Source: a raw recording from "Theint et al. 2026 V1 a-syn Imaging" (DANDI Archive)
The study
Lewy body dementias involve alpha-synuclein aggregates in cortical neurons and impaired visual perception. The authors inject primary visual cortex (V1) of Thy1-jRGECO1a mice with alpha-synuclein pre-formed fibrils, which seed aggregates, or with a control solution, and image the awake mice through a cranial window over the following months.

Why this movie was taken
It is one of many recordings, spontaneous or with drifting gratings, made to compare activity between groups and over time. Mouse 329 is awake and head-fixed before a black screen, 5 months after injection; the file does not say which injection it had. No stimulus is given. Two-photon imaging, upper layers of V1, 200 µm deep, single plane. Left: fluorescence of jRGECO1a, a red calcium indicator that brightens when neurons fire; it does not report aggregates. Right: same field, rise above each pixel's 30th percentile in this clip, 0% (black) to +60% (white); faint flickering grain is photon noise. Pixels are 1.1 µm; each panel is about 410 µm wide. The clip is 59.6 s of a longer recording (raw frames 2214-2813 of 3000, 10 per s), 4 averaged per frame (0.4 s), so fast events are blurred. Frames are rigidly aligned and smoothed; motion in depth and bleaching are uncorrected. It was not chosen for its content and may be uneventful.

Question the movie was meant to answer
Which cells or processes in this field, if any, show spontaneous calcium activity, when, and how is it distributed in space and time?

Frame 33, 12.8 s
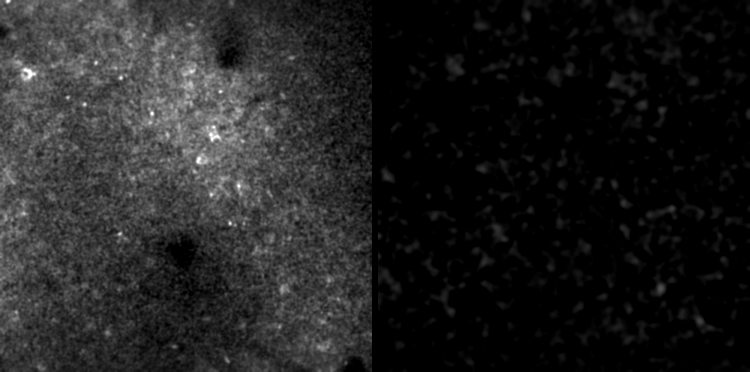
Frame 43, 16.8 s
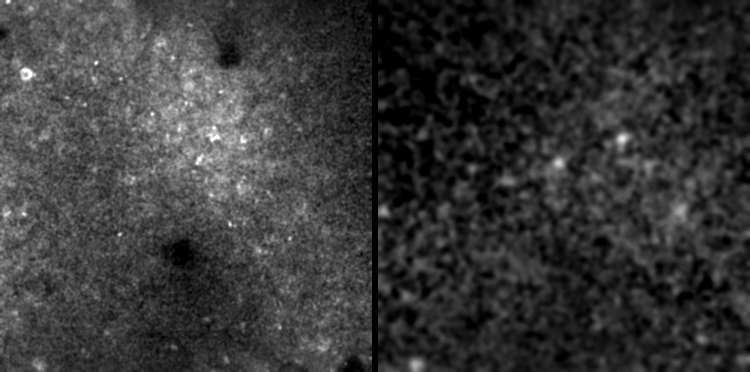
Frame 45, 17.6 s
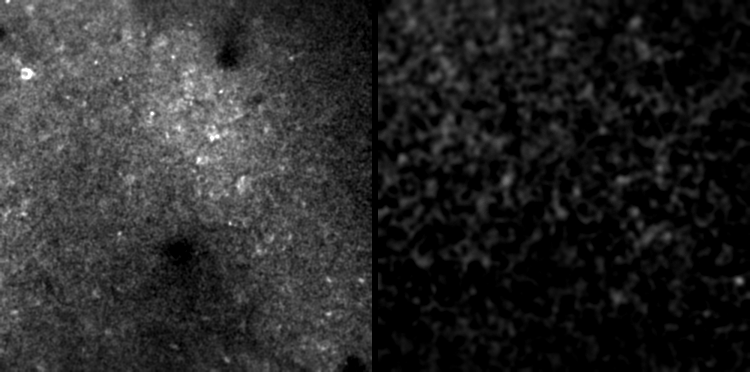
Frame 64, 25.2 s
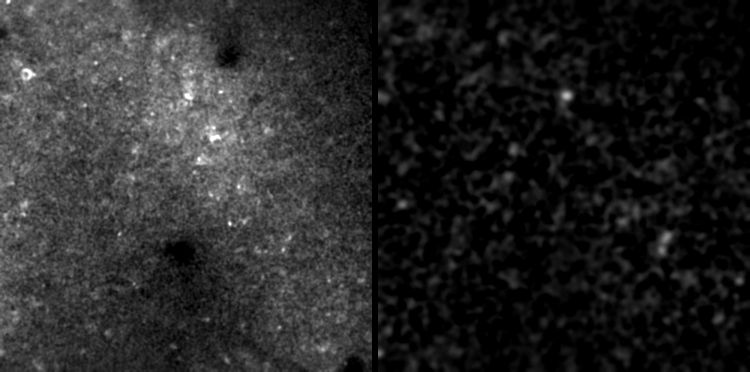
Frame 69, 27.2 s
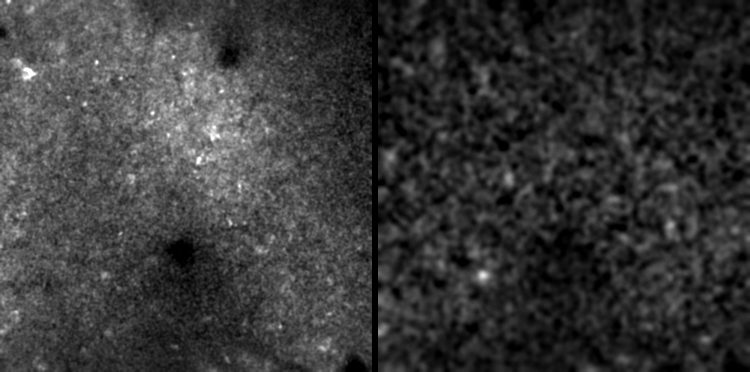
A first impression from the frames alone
Two sites nearly 400 µm apart light in the same frames on at least four occasions. Seen: the soma and the far-edge source are both raised at 10.0, 13.6 (soma weak), 34.0 and 47.6 s. At 10.0 and 34.0 s the soma about 145 µm from the ring joins them. The notes recognised the two-soma group on the ring's side but not this remote partner. The edge source also lights without the soma at 5.2, 17.6, 25.2, 28.8 and 30.4 s. Inference: a sparse, distributed co-active group could arise from common long-range or arousal input, even while neuropil is dim around the remote member. Pairs found by inspection can recur by chance, and only some frames were compared here.

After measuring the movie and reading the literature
Three far-apart V1 cells often light together
In one minute of spontaneous activity in one mouse's visual cortex, three small sites 190 to 390 micrometres apart brightened together more often than chance, a co-active group of a kind already well known, although what drives it was not recorded and a contribution from tissue movement is not fully excluded.

What could not be tested comes first. The pair cannot be followed in any other movie, since 0 of 4 show this field, and no running, pupil or injection record exists to test the cause.

In this minute of awake, unstimulated V1, mean pair correlation between active sources is near zero at every distance. Against that, a soma (A) and a compact far-edge source (E), 391 µm apart, are on together in 7 of 150 frames; shifting one trace gives 1.6 on average and never more than 5. Seven of A's 11 events include E, and six of E's 11 include A, so nearly half are not shared. A second soma (B) joins in 3 of the 7. The excess holds at five of five thresholds. The four frames the reader named are right, three were missed, and two of five 'lone' E frames have A weakly up. A-B and A-E are the two highest of 10,440 pairs and the only ones above the all-pair limit. Away from the named frames A-E remains 0.50, though this is the same minute.

Several measurements count against a simple reading. Regressing out field mean, image similarity, shift and regional neuropil lowers A-E to 0.34-0.39, below the all-pair limit that A-B still passes; in held-out frames it only just clears its own shifts (0.29 against 0.26). Joint frames fall when the field is dim (p=0.015). The brightest ring cell dims in 7 of 7 joint frames, even as a gain-free ratio. This may be movement in depth, or a cell suppressed as the others fire.

Could processing have produced it? Clip-wide baseline and contrast cannot create matched events at three sites; clipping there is at most 3.4%, and no frame repeats. Averaging four raw frames means 'together' is only within 0.4 s; order inside that is unknown. Excerpting one minute limits generality. A site/annulus ratio, which cancels local gain, leaves 0.57. Of 60 bright static structures 3.3% dim like the ring, and the coupling survives removal of ring, static contrast and field mean (0.47). I therefore hold real co-activity at about 0.85, with motion in depth as the main cause at about 0.12.

Cause is untested. The other sources do not follow (r 0.04-0.08), so uniform arousal drive is unlikely; drive to a subset, or recurrent coupling, remains open. E may be a dendrite.

The nearest opened paper, PMC8376248, already describes spontaneous coactive groups in V1 by the same shift test. Only this individual trio is new. The source paper could not be read. The finding is sound but ordinary; nothing ties it to alpha-synuclein.

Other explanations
1. Chance pairing found by inspection, about 0.03: checks are against it. The halves and held-out frames come from the same minute, so they are not an independent replication.
2. Axial motion or gain change as the main cause, about 0.12 (raised after). For: the field is dim at joint frames (p=0.015); the trio correlates -0.27 to -0.33 with field mean; nuisance terms explain 23-35% of their variance; the brightest ring cell dims in 7 of 7 joint frames even as a gain-free ratio, so this is not gain alone; mean contrast of static puncta correlates +0.20 to 0.22 with the trio. Against: a gain-free ratio leaves A-E at 0.57; of 60 bright static structures only 3.3% are below -0.2 and 5-6.7% above +0.2, so the ring is not typical; in the other dimmest frames the trio rises only 6.5-12% against 35-86% at named joint frames; residual in-plane shift at joint frames is at most 0.2 px; coupling survives removal of these terms (0.47).
3. A truly suppressed ring cell (state-related): compatible with a check, but the ring is 35% clipped in the display and its axial motion was not measured.
4. Neuropil contamination or a field-wide wave, about 0.02: annulus of A against E signal r=0.03, although the two annuli correlate 0.37 with each other.
5. Soma and process of one cell: unlikely at 391 µm in one plane; E is about 5 µm and may be a dendrite, so 'cell' is unproven for E.
6. Pathology-related synchrony: untestable.

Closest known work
Nearest: PMC8376248 (passages opened), Perez-Ortega et al. 2021, awake mouse V1 L2/3. Same: spontaneous coactive groups tested against circular-shift surrogates and plotted in space; some neurons correlate with locomotion. Differs: GCaMP, many cells over weeks, no fibril model. Left as new here: only this individual trio in this field, with no new principle.
PMC8643497 (passages opened): striatal PFF mice, S1; pairwise correlation raised during whisking, unchanged at rest. Differs: other cortex, group comparison; injection unknown here.
PMC5030095 (passages opened): in darkness 28% of V1 excitatory neurons are locomotion-responsive and about 10% are inhibited by locomotion. Differs: no distant-pair analysis in the passages read.
PMC6181368 (passages opened): Thy1-jRGECO1a lines; indicator accumulates in lysosomes, giving background fluorescence. No pair analysis seen.
PMC9197391 (abstract only): slices, ensemble neurons gain correlation after co-activation.

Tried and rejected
Same-pair replication in rec_16235943 and rec_16235941: other field. Phase correlation between fields was meaningless (r about 0.01).
Corrected: my earlier ring-cell result (r -0.08 with A, 0.02 with E) used an automatic source off the ring centre. At the ring centre r is -0.30, -0.37, -0.48 and remains negative as a ratio and in unclipped pixels (-0.24, -0.38, -0.40). My reading of the ring as a pure gain artefact is withdrawn.
Corrected: a random disc with r=0.6 with E had no logged position. With 1,000 discs kept off the trio, the maximum is 0.40 for A, 0.36 for E, 0.45 for B.
Display clipping at joint frames: 0.5%, 0%, 3.4% of A, E, B pixels; no identical consecutive frames.

